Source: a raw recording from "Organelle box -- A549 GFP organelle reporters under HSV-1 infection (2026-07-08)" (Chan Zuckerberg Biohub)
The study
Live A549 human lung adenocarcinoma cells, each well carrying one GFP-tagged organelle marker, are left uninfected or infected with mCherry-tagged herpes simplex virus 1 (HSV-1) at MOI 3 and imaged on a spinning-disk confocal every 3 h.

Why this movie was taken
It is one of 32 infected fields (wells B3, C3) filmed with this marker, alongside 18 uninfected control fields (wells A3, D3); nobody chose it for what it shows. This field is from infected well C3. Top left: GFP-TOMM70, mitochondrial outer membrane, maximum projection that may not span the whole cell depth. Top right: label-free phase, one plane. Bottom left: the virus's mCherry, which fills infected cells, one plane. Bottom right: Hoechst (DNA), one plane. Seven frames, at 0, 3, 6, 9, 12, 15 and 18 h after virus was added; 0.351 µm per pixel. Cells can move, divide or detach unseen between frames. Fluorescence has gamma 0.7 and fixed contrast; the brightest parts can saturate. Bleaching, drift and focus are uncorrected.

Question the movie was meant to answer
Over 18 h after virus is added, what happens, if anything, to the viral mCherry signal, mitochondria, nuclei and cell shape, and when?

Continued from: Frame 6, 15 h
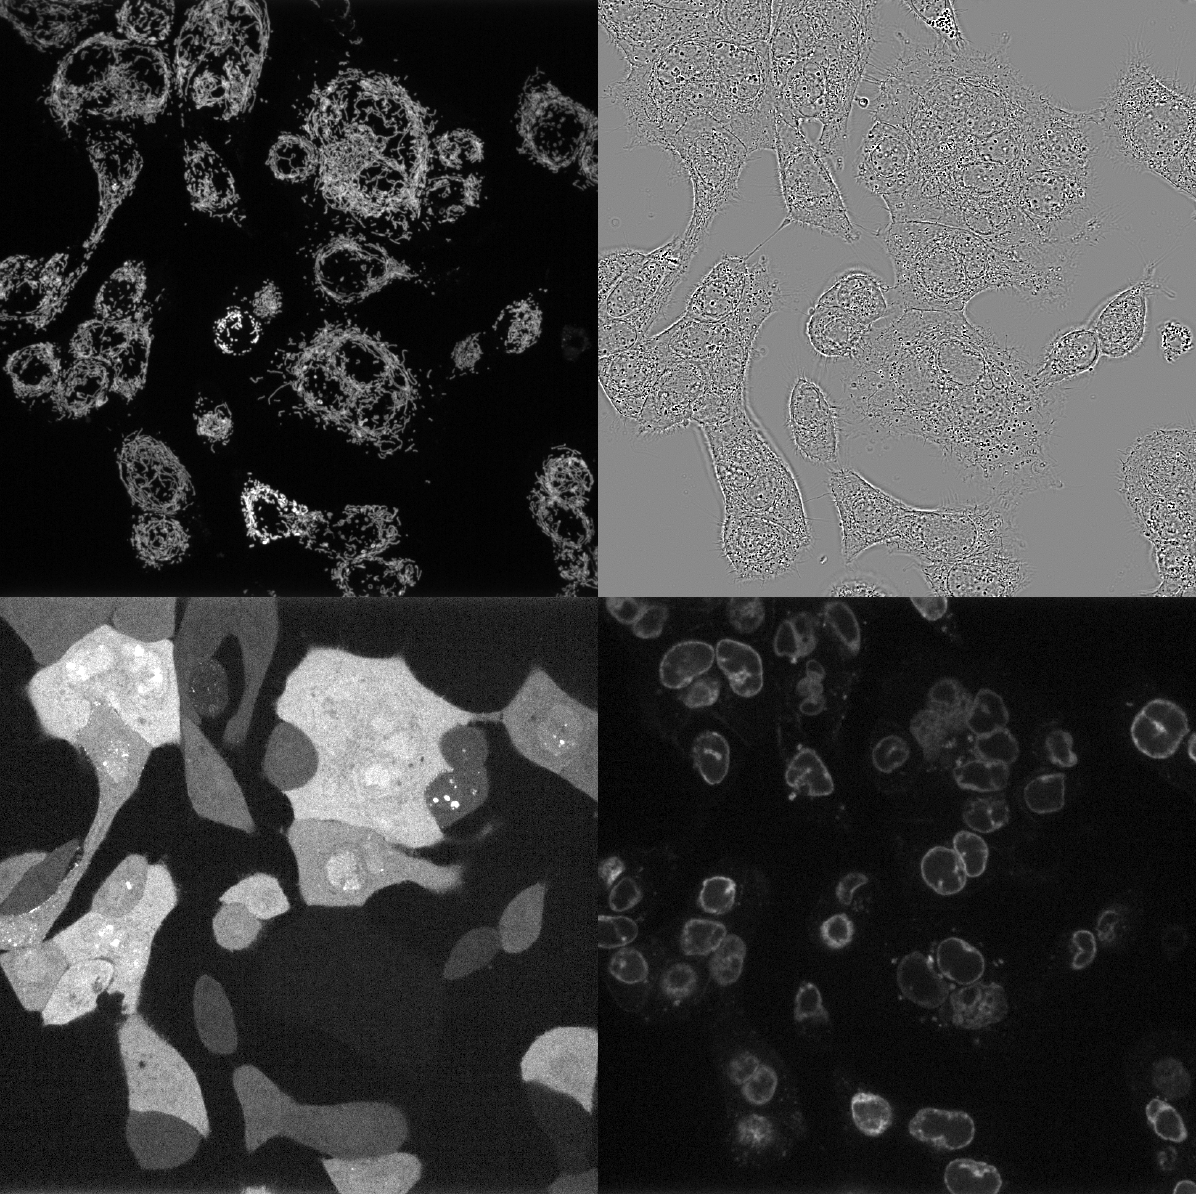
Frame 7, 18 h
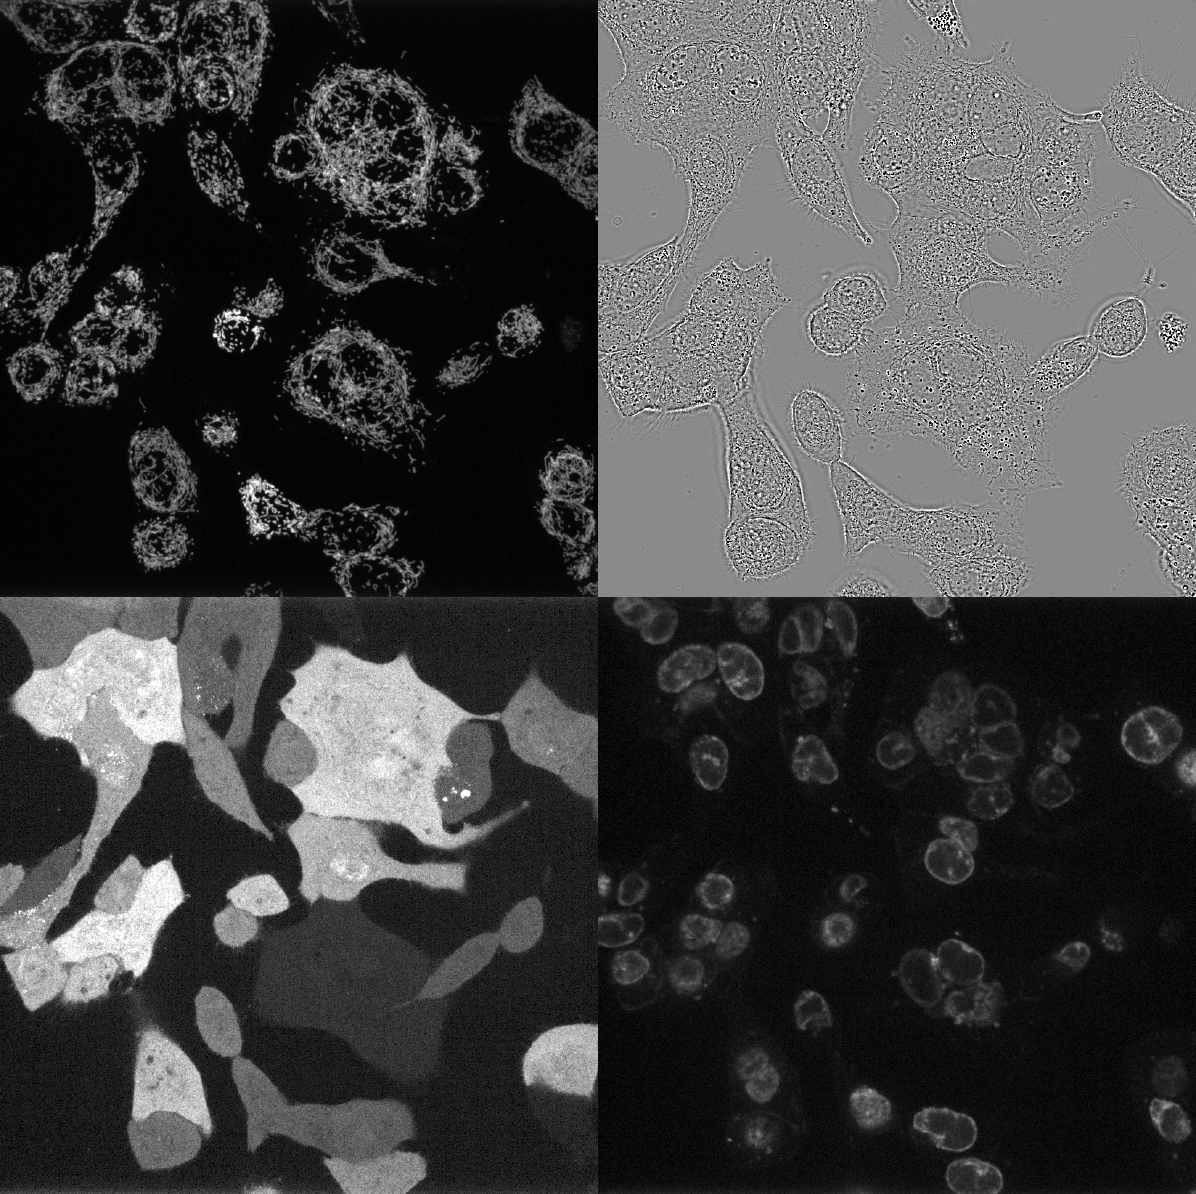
By 18 h nearly every cell in view is making viral mCherry. The wide central sheet, whose nuclei had already cleared, finally rises distinctly above background, to roughly a tenth of the syncytium's level. Its even signal, with no step among its three nuclei, shows one shared cytoplasm, as expected if the three separate cells seen there at 9 h fused. Dilution into this large volume and late expression could both explain its weak reporter.

The nuclear mCherry excess was not sustained everywhere. It has weakened in the right-edge cell and at the upper left, where cytoplasmic signal has nearly caught up, but patches persist in the cell below the syncytium. Redistribution or continued cytoplasmic synthesis could explain this, as could a shifted focal plane.

The mid-left cells contract and pull away from the lower-left pair, trailing retraction fibres, and sharp mCherry steps among them confirm that they remain separate cells. Mitochondria are now mostly short rods and dots in smaller cells; the large syncytium keeps some threads, but shorter than at 12 h. Most infected cells remain attached and nuclei are not lost in large numbers, so widespread lysis has not occurred by 18 h.

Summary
HSV-1 delivers its DNA to the nucleus, and viral genes then take over the cell. Here that takeover was asynchronous. Viral mCherry was absent at 0 h and essentially absent at 3 h, detectable in a minority of cells at 6 h, in about three quarters by 9 h and in nearly every cell by 15–18 h. Host chromatin withdrew to the nuclear rim in several positive cells by 6 h and in most by 15 h, with some nuclei enlarged, consistent with growing viral replication compartments, although viral DNA was not labelled. Cells apparently fused in steps: an upper-left pair by 6 h, the upper-centre island between 6 and 9 h, and three central cells between 9 and 12 h. Mitochondria first lengthened from compact caps into threads (3–6 h), then shortened from 12 h; the large syncytium kept long threads to 12 h and shorter ones afterwards. Cells drew in between 3 and 9 h, opening gaps, yet most were still attached at 18 h.

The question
Largely answered for timing. The viral signal begins between 3 and 6 h, then rises and spreads through 18 h, at different times in different cells. Nuclear clearing is visible at 6 h and common from 9 h; in the uninfected fields compared, chromatin showed no such withdrawal. Early mitochondrial lengthening occurred in this and two other infected fields but in none of three uninfected ones, which kept caps and short rods, so virus is the likely cause. Late shortening is less specific, because uninfected mitochondria also shortened somewhat by one measure. Cell-covered area fell from about 71% to 61% of the field between 0 and 9 h, and fell in the other infected fields while uninfected fields kept filling, so contraction is probably viral. Rounding of single cells is not, by itself: some were round at 0 h. Six fields from four wells support the direction of these changes; their size needs all fields.

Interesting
1. *Selective fusion.* The large syncytium formed mostly from cells at background mCherry at 6 h, and the central three fused before any clear reporter, yet other neighbours kept sharp mCherry borders through 18 h. Fusion could depend on local glycoprotein levels or receptor access, or on a syncytial mutation in gB or gK; glycoproteins from incoming virions might also contribute. Fusion is likely; the cause is unknown. Test with split-GFP cells, gD-blocking antibody and viral sequencing.

2. *Remodelling without reporter.* The central multinucleate sheet had cleared nuclei at 15 h but mCherry barely above background until 18 h. Its large volume may dilute the reporter, or reporter expression may lag behind replication. The mismatch is fairly certain. Test by staining ICP4 and ICP8 and labelling new DNA.

3. *Mitochondria lengthen, then shorten.* Threads grew as early as 3 h, before reporter, and the syncytium's were longest at 12 h and clearly shorter by 15 h. Other work reports elongation at 8–12 h (PMC11045090) and fragmentation linked to viral UL12.5 (PMC8609356). The early change is fairly certain, its mechanism a guess. Test with UV-inactivated virus, DRP1 phosphorylation and a UL12.5 mutant.

